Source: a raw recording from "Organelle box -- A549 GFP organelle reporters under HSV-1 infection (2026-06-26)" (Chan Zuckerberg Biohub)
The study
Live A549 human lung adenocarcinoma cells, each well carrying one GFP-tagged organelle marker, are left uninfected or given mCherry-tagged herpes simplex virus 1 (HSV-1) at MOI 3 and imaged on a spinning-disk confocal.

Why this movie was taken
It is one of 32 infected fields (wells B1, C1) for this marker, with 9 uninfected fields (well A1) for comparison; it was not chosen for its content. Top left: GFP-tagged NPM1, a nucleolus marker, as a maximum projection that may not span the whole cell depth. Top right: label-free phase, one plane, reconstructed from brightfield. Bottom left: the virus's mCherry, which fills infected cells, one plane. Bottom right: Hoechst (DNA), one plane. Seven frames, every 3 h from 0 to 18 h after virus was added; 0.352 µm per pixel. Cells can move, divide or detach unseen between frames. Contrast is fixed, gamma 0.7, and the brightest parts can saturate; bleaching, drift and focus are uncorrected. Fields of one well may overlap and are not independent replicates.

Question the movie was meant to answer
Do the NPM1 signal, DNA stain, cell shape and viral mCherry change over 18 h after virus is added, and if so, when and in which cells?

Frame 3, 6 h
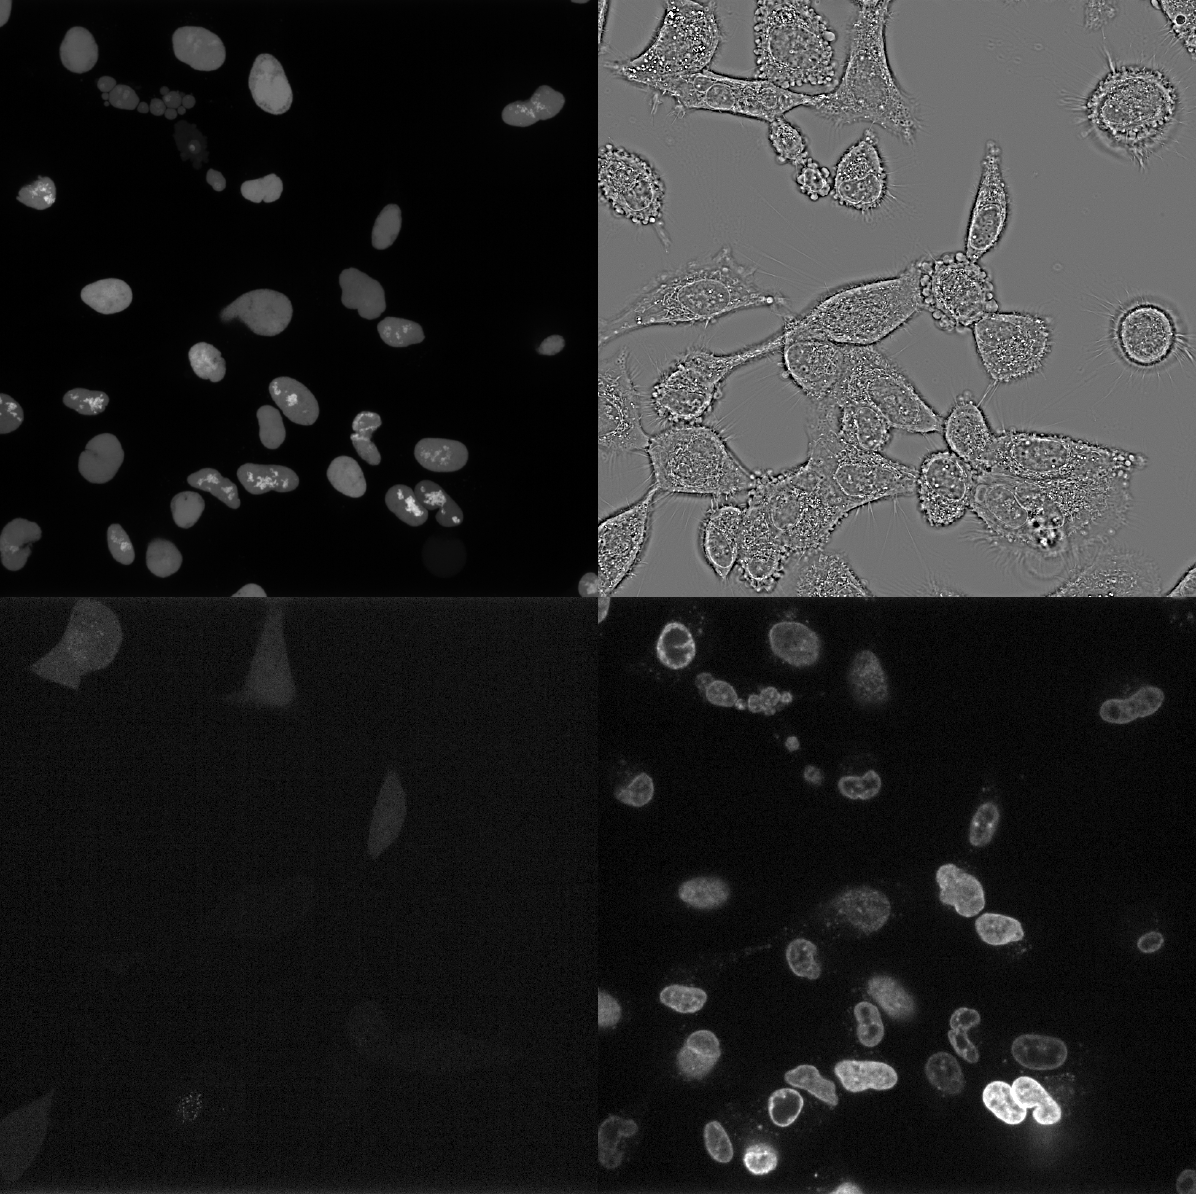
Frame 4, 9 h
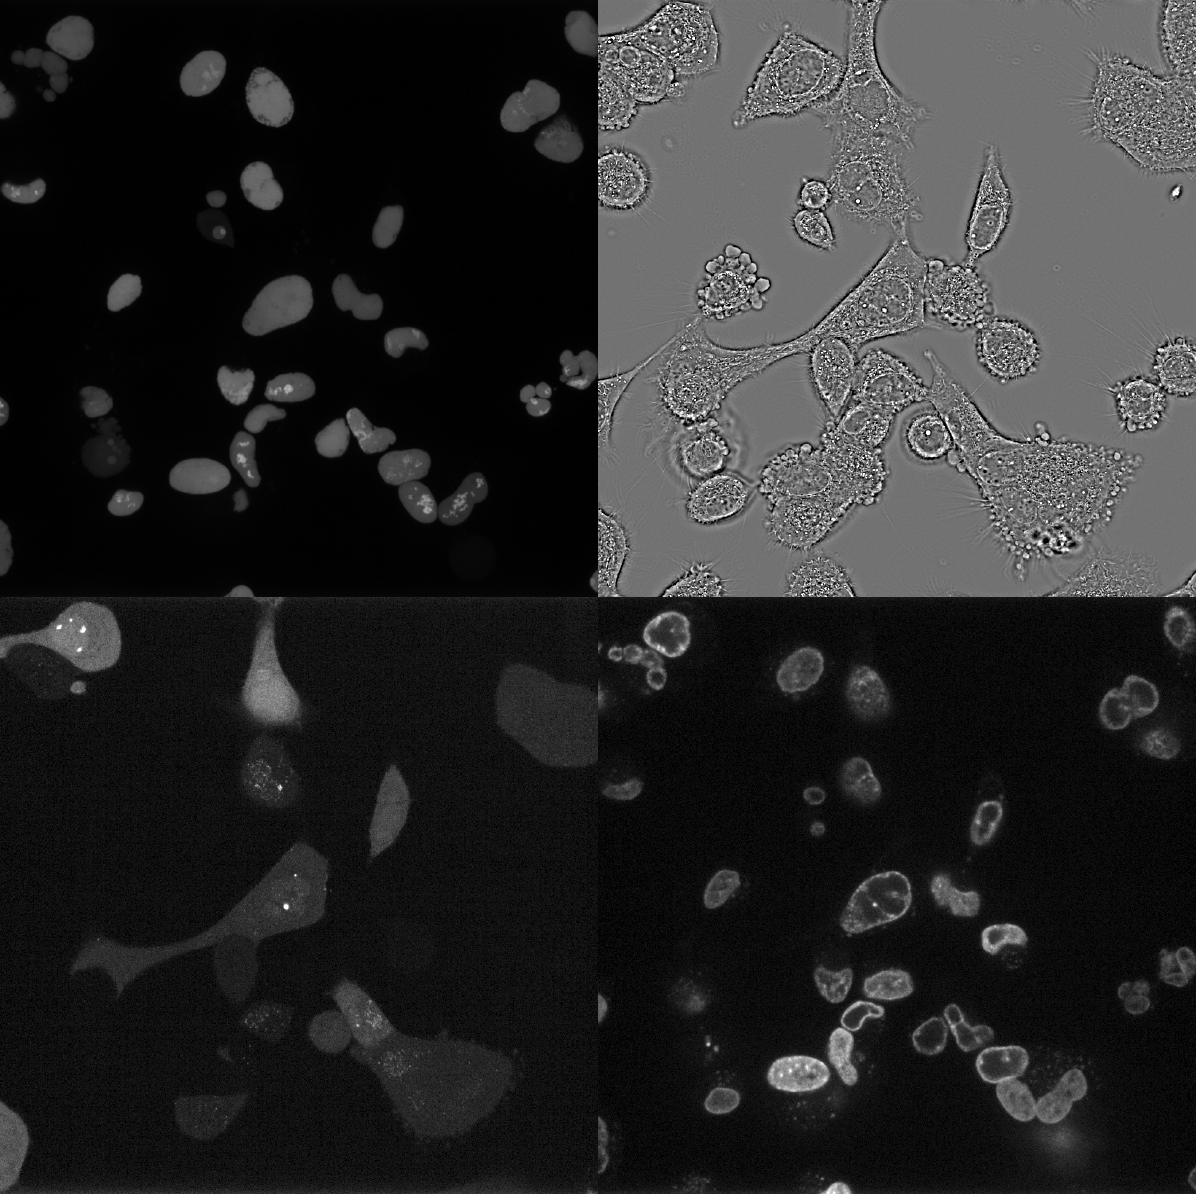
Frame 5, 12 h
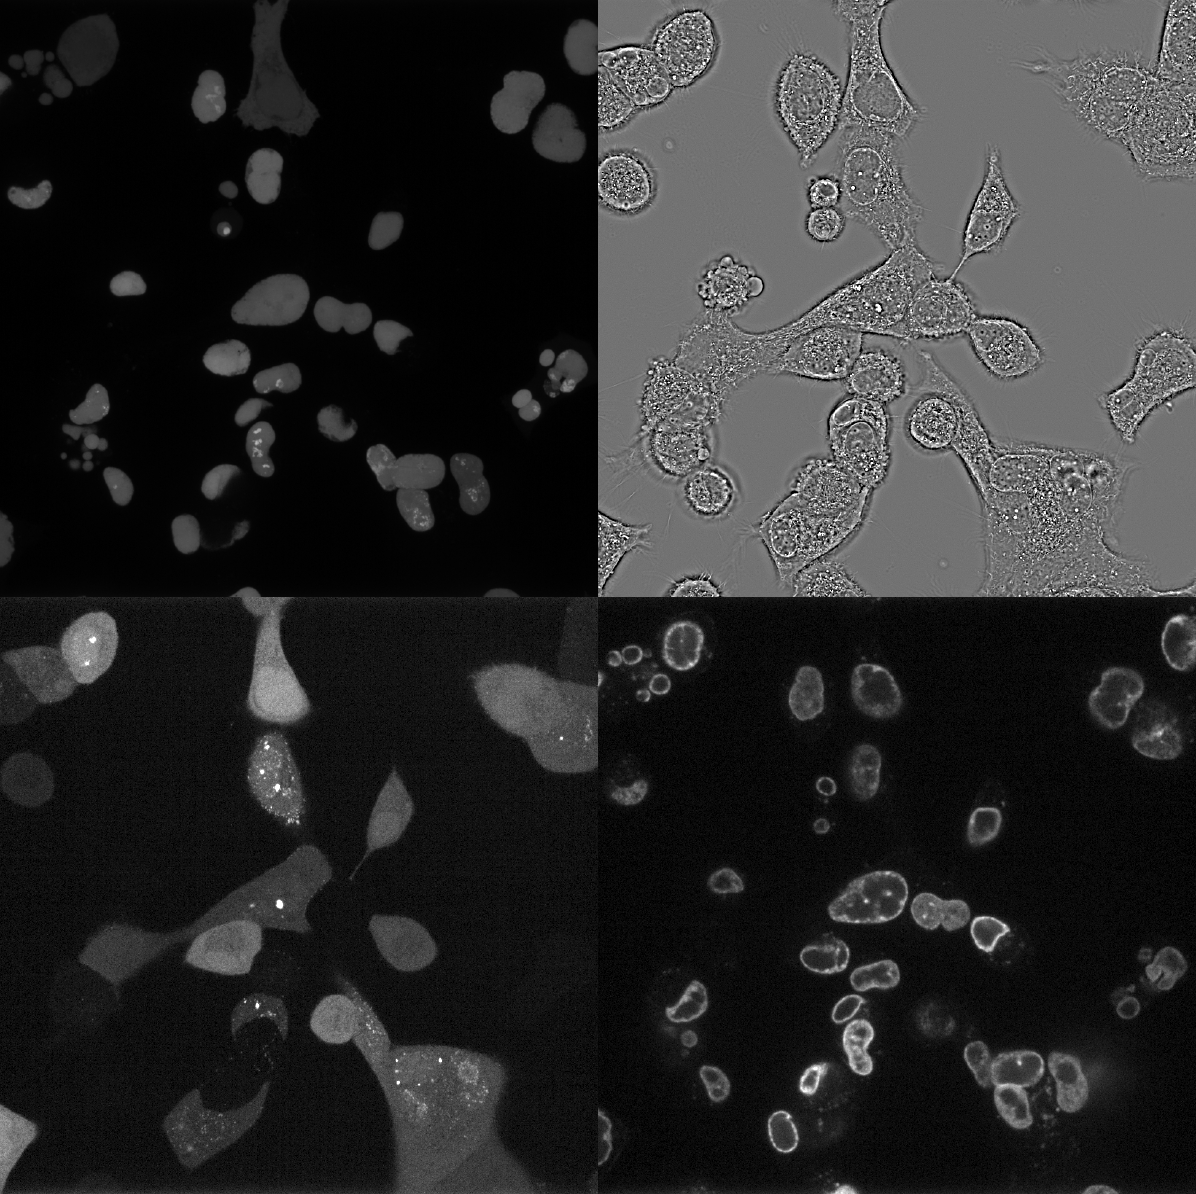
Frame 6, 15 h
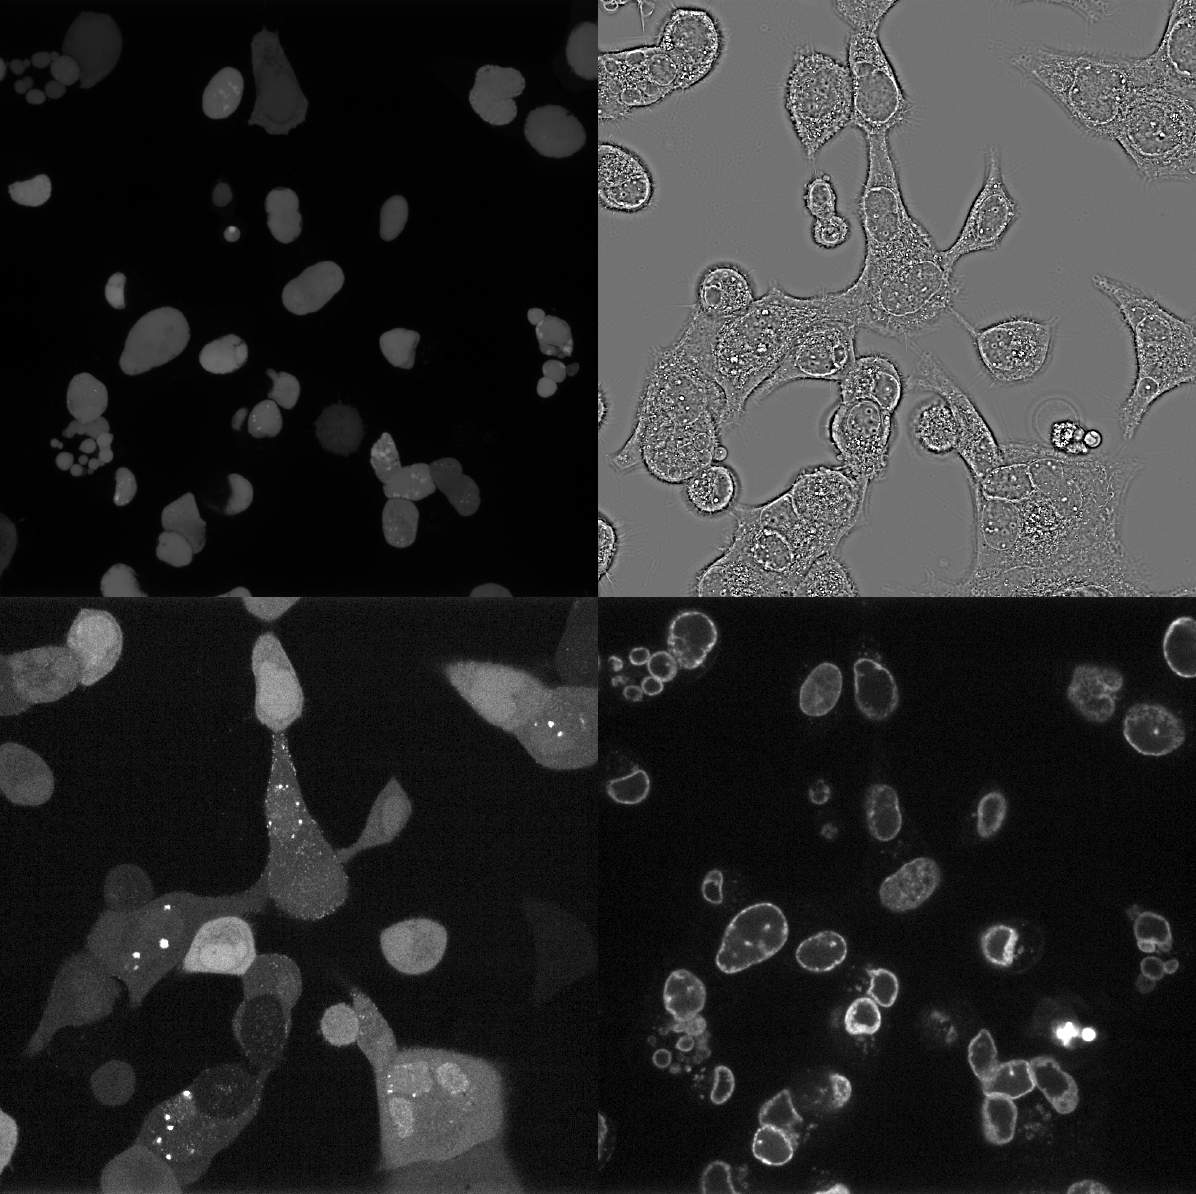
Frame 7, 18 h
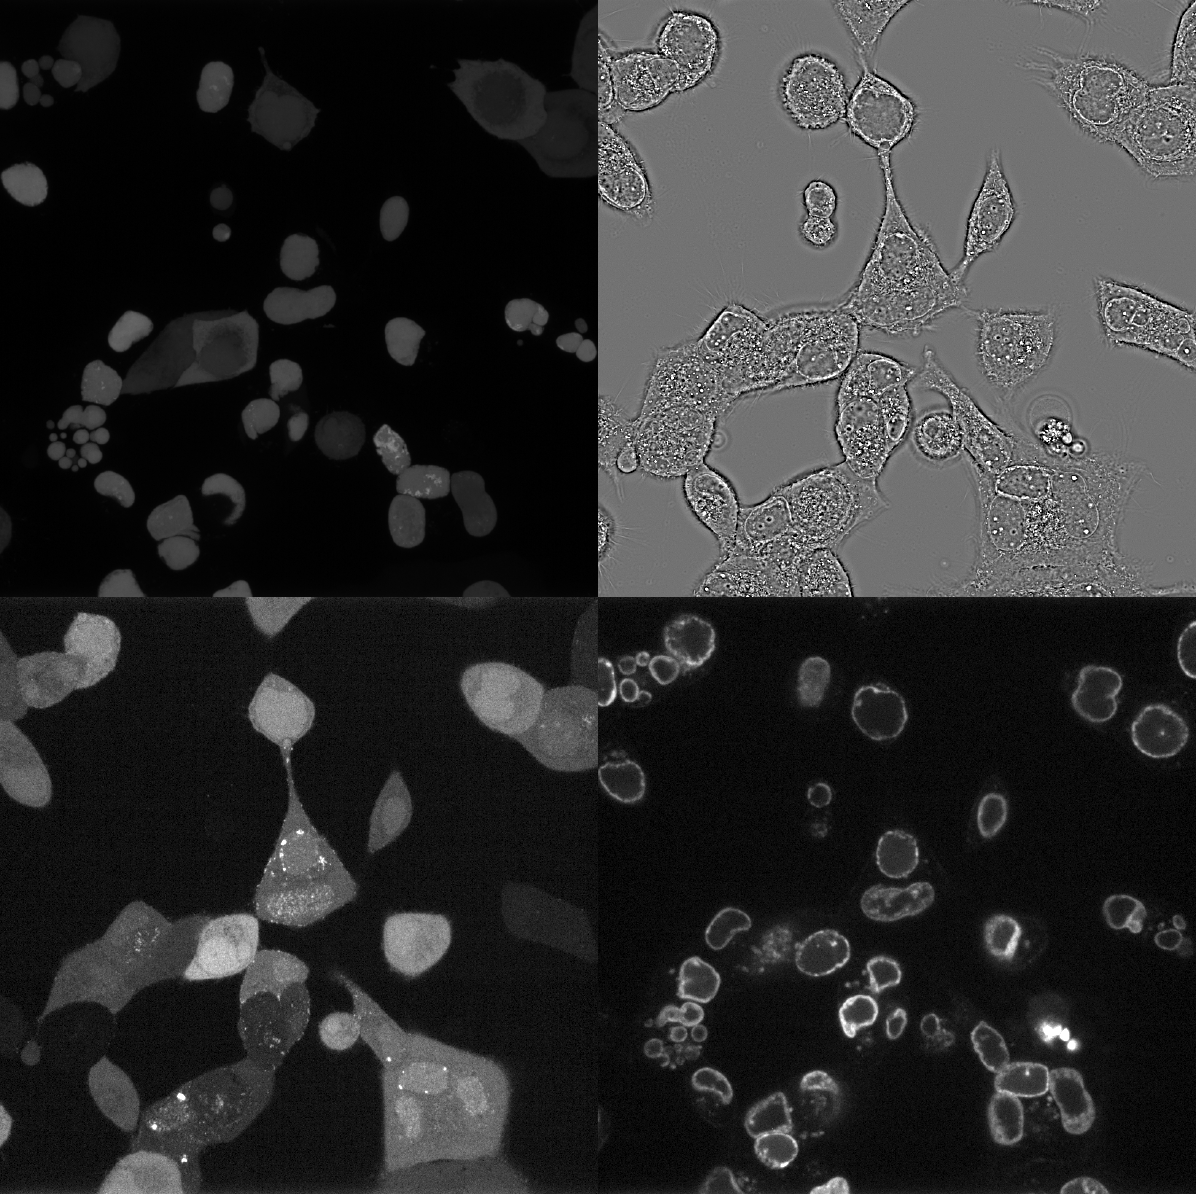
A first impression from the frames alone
NPM1 clusters return in one infected nucleus while neighbouring nuclei in the same sheet lose theirs. This nucleus is nearly uniform for NPM1 at 12 h, has small clusters at 15 h and prominent ones at 18 h, inside a sharp Hoechst rim. Its two neighbours decline to uniform NPM1 or specks over the same period. Established knowledge: HSV-1 disperses nucleolar proteins, so a return during rim formation is unexpected. Inference: NPM1 may re-condense on residual nucleolar or viral RNA, or nuclei in shared cytoplasm may be at different stages. Nuclei may also have swapped places or shifted in depth between frames.

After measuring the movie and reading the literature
Nucleolar protein clusters return in three herpes-infected nuclei
In three infected nuclei, from two fused cells in one culture well, the nucleolar protein NPM1 spread out almost evenly and then appeared in clusters again by 18 h, while other nuclei in the same fused cells did not regain theirs; whether they truly re-formed needs full-depth imaging.

The test that would settle this, the full z-stack, is not available, and no stain identifies the clusters. What follows is three nuclei in two fused cells of one well.

Herpes simplex virus 1 is known to scatter NPM1 (B23) through the nucleus with the help of its UL24 protein. That is plain here: nearly all uninfected nuclei keep NPM1 clusters (96-100 %), while in the four infected fields the clustered fraction falls to 7-16 % by 18 h.

One nucleus of three in the main sheet went the other way. At 12 h no pixel in the measured disc exceeded 1.3 times the median; by 18 h 17 % did, and the maximum rose from 57 to 95 while the median stayed at 40-44. Moving and resizing the disc did not change this. Its two neighbours smoothed out over the same frames. A Hoechst spur kept from 9 to 18 h shows it is the same nucleus. A trace of a cluster remains beside the spur at 12 h and the return includes that spot, which suggests, but does not show, regrowth on a remnant.

In B_1_4, two touching nuclei of one syncytium were clustered at 9 h, smooth at 12 and 15 h, and clustered at 18 h. Two other nuclei of that ring stayed flat from 12 to 18 h (ratios 1.05-1.11) and the rest look smooth.

The projection could have produced this if clusters lay outside its depth at the smooth times. A C_1_8 nucleus lost and regained clusters as it went out of focus, so the risk is real. In the main case the rim stays sharp, the median does not move, and the touching nucleus shows clusters in the same 12 h projection. In B_1_4 the depth control is weaker at 15 h, a detached body overlies the pair then, and the return is seen in one frame only.

Other evidence against: neither movie from well C1 has a convincing case, whole-nucleus segmentation of the main nucleus failed at 12 h, and the automatic screen missed at least one of three known cases, so neither frequency nor absence is established. The one control hit followed a division.

The observation stands. The interpretation is partly supported: a nuclear swap is excluded for the main case from 9 h on, re-clustering is the best reading, and RNA seeding or any viral cause is untested. Different infection stages explain asynchrony, not reversal.

The nearest paper opened, PMC3019417, reports dispersal; the return in followed nuclei is what remains new. The primary 2011 B23 paper could not be read. Full-depth stacks at short intervals with fibrillarin and nascent rRNA would decide it.

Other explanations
1. Clusters outside the projected depth at 12 h (about 25 %). For: a C_1_8 nucleus lost and regained rim clusters just as its Hoechst blurred at 12 h. Against for the main case: Hoechst rim sharp throughout (0.20, 0.19, 0.22, 0.23 at 9-18 h), median unchanged, and the touching lower nucleus shows clusters in the same 12 h projection (1.86). Against for B_1_4: a touching nucleus shows specks at 12 h and rims are sharp; but at 15 h a detached body overlies the pair and no nucleus in the ring shows clusters, so there is no depth control at that time. Hoechst is one plane, so its focus does not prove the projection's range.
2. A different nucleus moved in (under 5 % main; somewhat more in B_1_4, where identity rests on ring order and internal Hoechst dots).
3. Unmasking by dimming nucleoplasm (under 5 % main: 57 to 95 at stable median). In B_1_4 medians fell, but maxima rose from 24 to 42 and 26 to 50 between 15 and 18 h.
4. Overlap or mCherry bleed-through (under 5 %): 101 inside, 102 outside clusters in mCherry at 18 h. The upper-left nucleus keeps clusters but the returning upper clusters lie on the far side from it.
5. Nuclei at different infection stages: explains asynchrony, not reversal by itself.
6. Rebuilding after division: seen in a control (A_1_4, condensed Hoechst at 15 h); no condensation seen in the three infected nuclei.
7. New NPM1 bodies that are not nucleoli: cannot be separated from remnants here.

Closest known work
Nearest opened: PMC3019417 (meeting abstract): HSV-1 redistributes B23/NPM1, UL24 is involved and alone suffices. Same: dispersal. New here: dispersal followed by return in one followed nucleus, in 3 nuclei.
PMC9412354 (passages): in KSHV lytic cells NPM1 is diffuse or in marginal nucleolar staining, and fibrillarin is in 1-3 late peripheral foci; it cites persistent rRNA transcription late in HSV-1 infection. Fixed cells, another virus, no reversal.
PMC10535440 (passages): UL24-driven nucleolin dispersal in fixed cells at 18 h; a UL24 mutant gives syncytia.
PMC4704560 (passages): HSV-1 US11 accumulates in nucleoli and binds NPM1 in vitro; a possible mechanism only.
PMC2885023 (abstract only): UBF is recruited to HSV-1 replication compartments.
Lymberopoulos 2011 (Virology), the primary B23 paper, is cited in PMC10535440 but was not opened and could describe intermediate patterns.

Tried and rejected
Automatic tracking and return screen on six movies. In four infected fields, 158 three-hour links from 9 h on began dispersed (26 + 36 + 66 + 30; links, not distinct nuclei); controls had 0 of 77 and 0 of 68. The relaxed screen gave 9 infected hits; 1 was clean on viewing (lower B_1_4 nucleus). The others were mismatches, cytoplasmic leakage, split objects, or one weak case (main, near 121,485, which kept one cluster at 12 h). Of three cases known by eye, the relaxed screen found one, the stricter screen of a check found two, and neither found the left B_1_4 nucleus. So no rate can be given and the 0 in well C1 is weak evidence of absence.
B_1_4 third nucleus: discs gave an apparent rise at 18 h (1.55 in a check, 1.62), but the discs ran over background (p5 1.4 and 3.2) and reach its neighbour; the image shows it smooth apart from a faint speck. Not counted. The discs for the right-hand ring nucleus also touched background and were not used.
NPM1 clusters versus phase: correlations near zero, so phase gives no independent confirmation. Field-wide blur at 12 h: not seen in the Hoechst channel. Row or column seam: no consistent anomaly.

